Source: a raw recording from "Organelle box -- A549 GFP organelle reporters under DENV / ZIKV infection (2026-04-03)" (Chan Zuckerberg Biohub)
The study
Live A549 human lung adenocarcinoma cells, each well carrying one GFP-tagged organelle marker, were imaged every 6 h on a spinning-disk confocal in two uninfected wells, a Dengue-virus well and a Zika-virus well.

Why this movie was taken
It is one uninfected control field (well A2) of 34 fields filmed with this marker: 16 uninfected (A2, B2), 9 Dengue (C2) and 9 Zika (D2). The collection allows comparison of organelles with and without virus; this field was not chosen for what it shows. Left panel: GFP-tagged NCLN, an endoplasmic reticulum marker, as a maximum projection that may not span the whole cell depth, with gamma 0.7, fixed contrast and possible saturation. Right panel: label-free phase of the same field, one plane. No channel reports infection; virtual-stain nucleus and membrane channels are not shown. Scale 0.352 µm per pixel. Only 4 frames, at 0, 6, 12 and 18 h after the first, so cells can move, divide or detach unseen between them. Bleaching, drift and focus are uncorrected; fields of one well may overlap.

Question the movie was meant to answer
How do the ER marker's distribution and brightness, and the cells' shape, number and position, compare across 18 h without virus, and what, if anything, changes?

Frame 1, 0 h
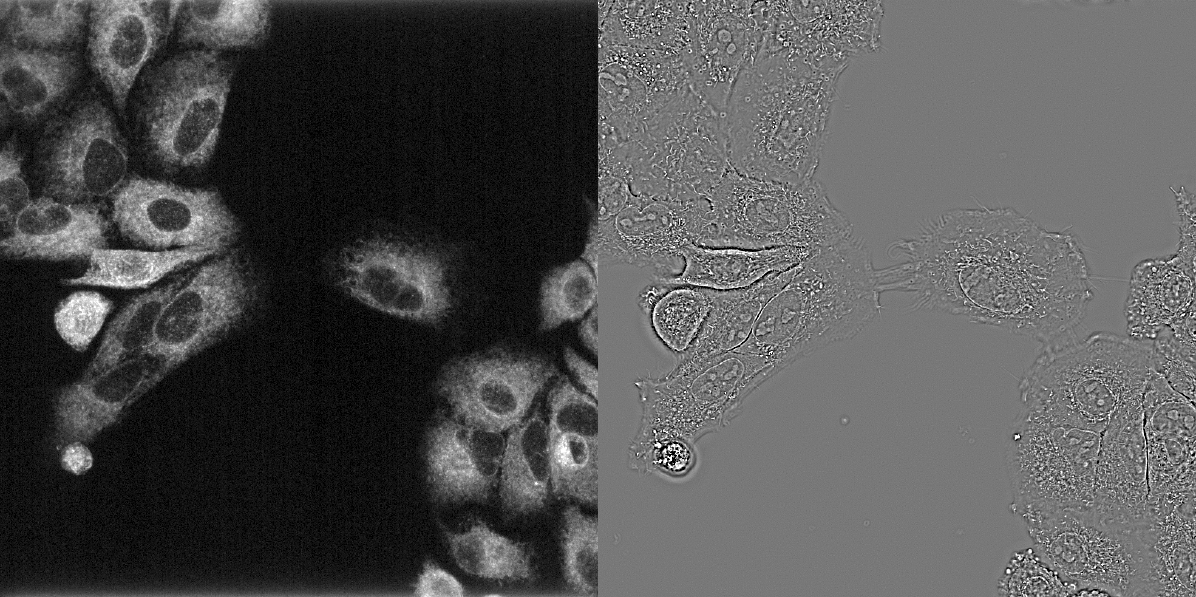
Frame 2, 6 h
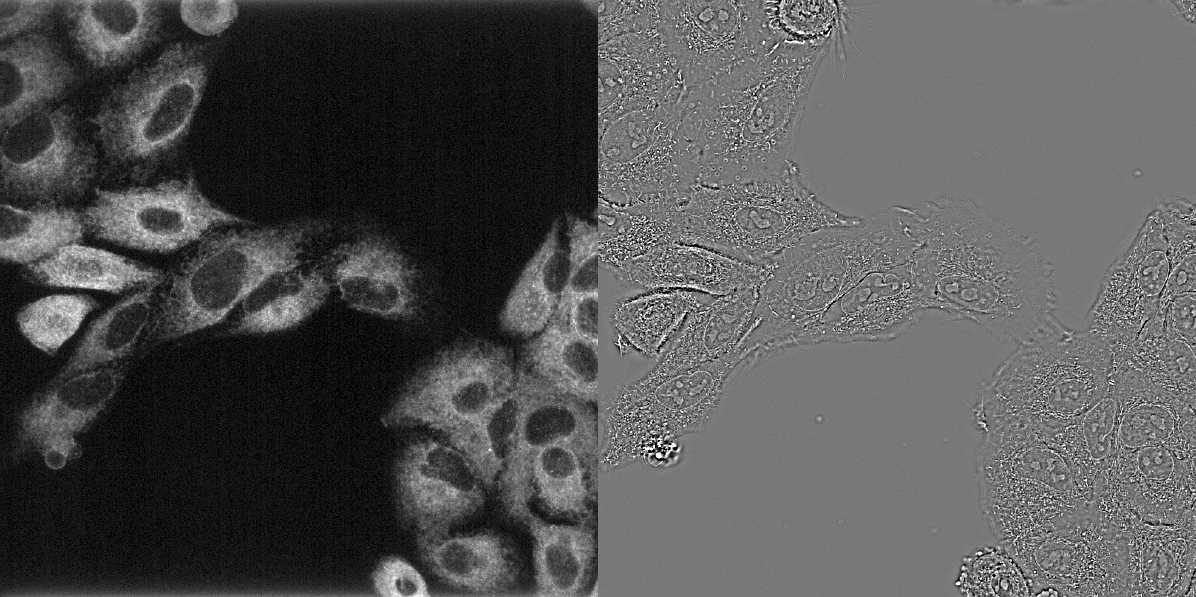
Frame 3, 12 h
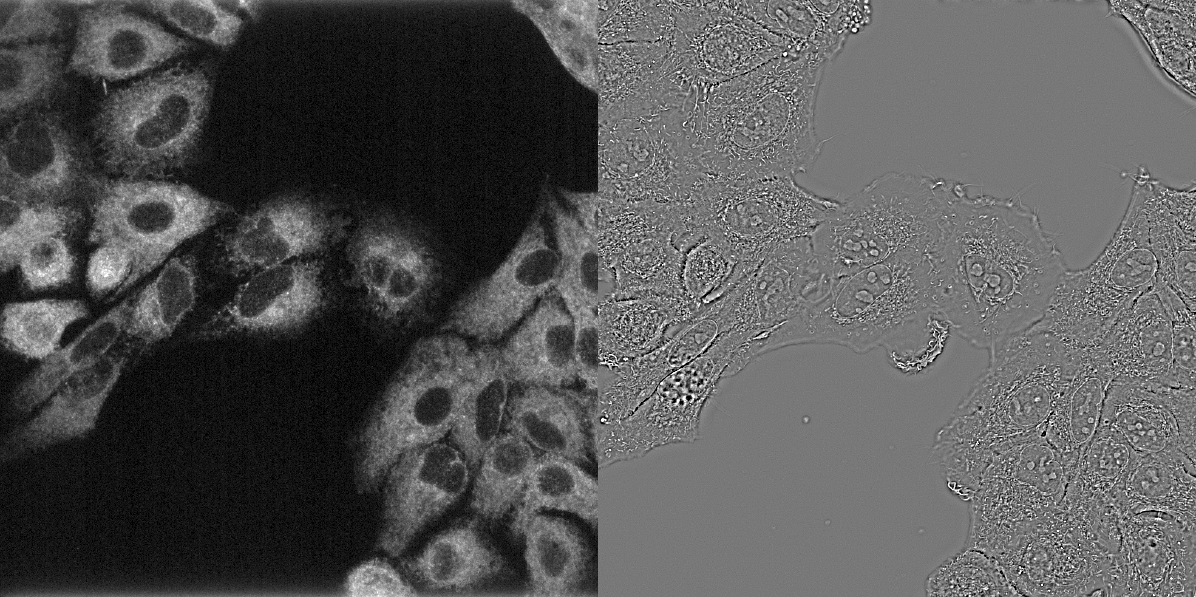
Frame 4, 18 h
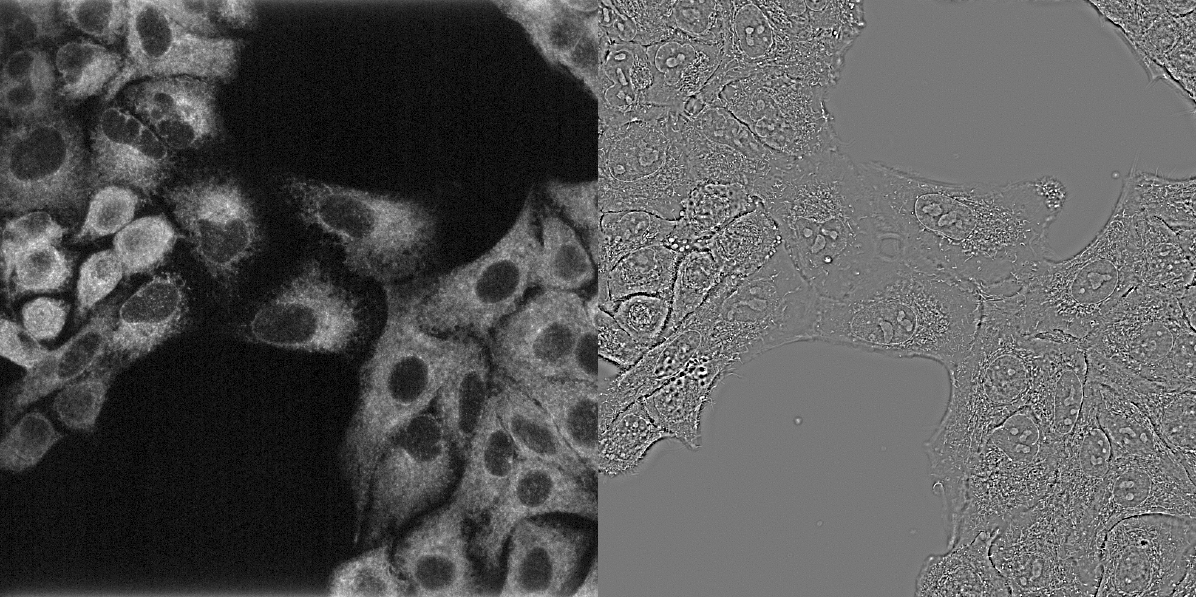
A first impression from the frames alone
Putative sister cells mirror each other, with nuclei against the shared border and ER on the far sides. At 18 h the two lobed-nucleus cells press their nuclei toward a common seam, and each holds its dense NCLN-marked ER on the side away from the other. At 12 h the bridge pair, which may also come from an unseen division, looks similar: both nuclei lie near the shared border and most ER lies away from it. The earlier notes read the bridge asymmetry as migration polarity. Mirror symmetry suggests that some of it could be left over from division, or come from daughters moving apart. By 18 h the bridge cells' ER faces the right island, so a division-derived axis might later be replaced by a migration axis. Sisterhood is inferred, and two pairs are a small sample.

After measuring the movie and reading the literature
Back-to-back nuclei are common between close neighbours
One of the two cell pairs named really does look like mirror images, but in four uninfected fields 57 of 122 neighbour pairs with close nuclei look the same; cell geometry explains much of this but not all, and the movies cannot show whether the cells were born together.

The test this claim needs, sisters against unrelated neighbours at the same nuclear spacing, cannot be run: frames are 6 h apart and few divisions are secure. What follows concerns the arrangement, not its cause.

Of the two pairs named, one is a clear mirror. At 18 h two cells with strongly lobed nuclei lie along a sharp seam, their ER offsets 138° apart and both away from the seam. The automated measure missed this pair through incomplete nuclear outlines, but the phase panel shows the same layout, so projection or gamma is an unlikely source. One cell occupied that place at 12 h, so common birth is plausible but unseen. The 12 h bridge pair is weak: its ERs are only 68° apart and both lie mainly along the bridge, and the 6 h pair there was not mirrored.

The arrangement is common. In 14 frames of four uninfected fields, 57 of 122 neighbour pairs with nuclei within 5 µm were mirrored, against 12% of pairs beyond 10 µm; it occurs in all four fields. Some of these are probably two nuclei in one cell; without those I suspected by eye, 44 of 101 remain. ER brightness adds little to cell shape (r=0.91), so the question is why nuclei sit at a shared border.

I expected packing alone to explain this, and a direct test went against it. Random nuclei in the same outlines give 28% mirrored close pairs, and rotated nuclei 31%, against 48% of 94 real pairs by the same measure; close nuclei are also commoner than chance. Geometry thus accounts for a large share, not all. The outlines depend on the nuclei, and an excess persists between distant nuclei, so some of it may be a method bias. Pairs also recur between frames.

Division could supply the rest. Most close-range mirror cells have one mirror partner (102 of 108), as sisters would. But a pair from a rounded cell was mirrored at 18 h and not at 6 h, another likely division gave largely central nuclei, and six cells mirror two partners. Contact-driven nuclear placement would fit as well, and no marker here separates them.

The record has no paper. The nearest work I opened describes mirror-image daughters in zebrafish neural tissue; others concern centrioles in new daughters and ER in nuclear positioning. What is left as new is a count in A549 cells without a cause. Sisterhood remains open; interest is low.

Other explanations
1. Leftover from division (about 35% as a contributor in the 18 h pair; about 20% as a main source of the population excess). For: one cell (nucleus about 199 µm²) at 12 h, two with nuclei of 160 and 176 µm² and ER sums of 733 and 748 at 18 h; sisterhood inferred, about 80%. Abundance does not argue against it: 102 of 108 close-range mirror cells have only one mirror partner, so most could be sister pairs. A pair from a rounded cell in other2 is mirrored at 18 h (1.00, 0.74). Against: that pair was not mirrored at 6 h (0.22, 0.37), so the axis was not simply kept; a likely division in other3 has largely central nuclei by 12 h (by eye); 6 of 108 cells mirror two partners.
2. Shared polarity along the bridge, perhaps migration (about 60% for the 12 h pair). For: both ERs point right. Against: travel cannot be followed between frames.
3. Contact-driven nuclear placement (about 25% as a contributor). Fits the excess; no junction or centrosome marker.
4. Two nuclei in one cell: 11 of 16 pairs I suspected by eye score as mirrors, inflating the count; excluding them leaves 44 of 101. Not the 18 h pair, which has a seam.
5. Projection or display (<3% for the 18 h pair). A partial-depth projection or gamma could shift ER offsets, but the phase plane shows the same layout and at most 0.03% of GFP pixels reach 254 grey levels.

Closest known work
Nearest opened: PMC2791883 (passages read): zebrafish neural divisions give daughters with mirror-image apico-basal polarity. Same: mirror polarity after division. Differs: embryonic epithelium, Pard3, no ER, no flat cancer line.
PMC2893098 (passages read): centriole movement through cytokinesis in HeLa, MCF 10A and KP-7.7. Same: organelle position in new daughters. Differs: centrioles only; movement to the bridge was occasional and cell-line dependent.
PMC9120458 (passages read): ER remodelling in rearward nuclear positioning of wound-edge fibroblasts. Same: ER and nuclear position. Differs: migration, no pairs.
PMC5702049 (abstract only): 70% of gut-organoid sisters stay neighbours; no ER.
From memory, untested: Albrecht-Buehler's mirror-image daughter 3T3 cells; Dupin et al. on cadherin contacts (PMC2712957, not in the open collection).
Left as new: only the count of ER-outward neighbours in A549, without a cause.

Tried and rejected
Not possible: a sister versus non-sister comparison at equal gap (too few secure divisions), which is the test the reader's claim needs.
Run and against me: the random-placement and rotation nulls, which reject packing alone as measured.
Rejected methods: automatic nuclear detection took gaps between cells for nuclei; an intensity watershed lost many cells. Used instead: a valley-cost partition from hand seeds, approximate. Random ER orientation (13.6 of 122 expected, 57 seen) was rejected as a null because it ignores geometry. The list of suspected two-nucleus cells was made by eye, after seeing the first results. The bridge cells' identities across 6-18 h are ambiguous, so their later change of axis was not tested.

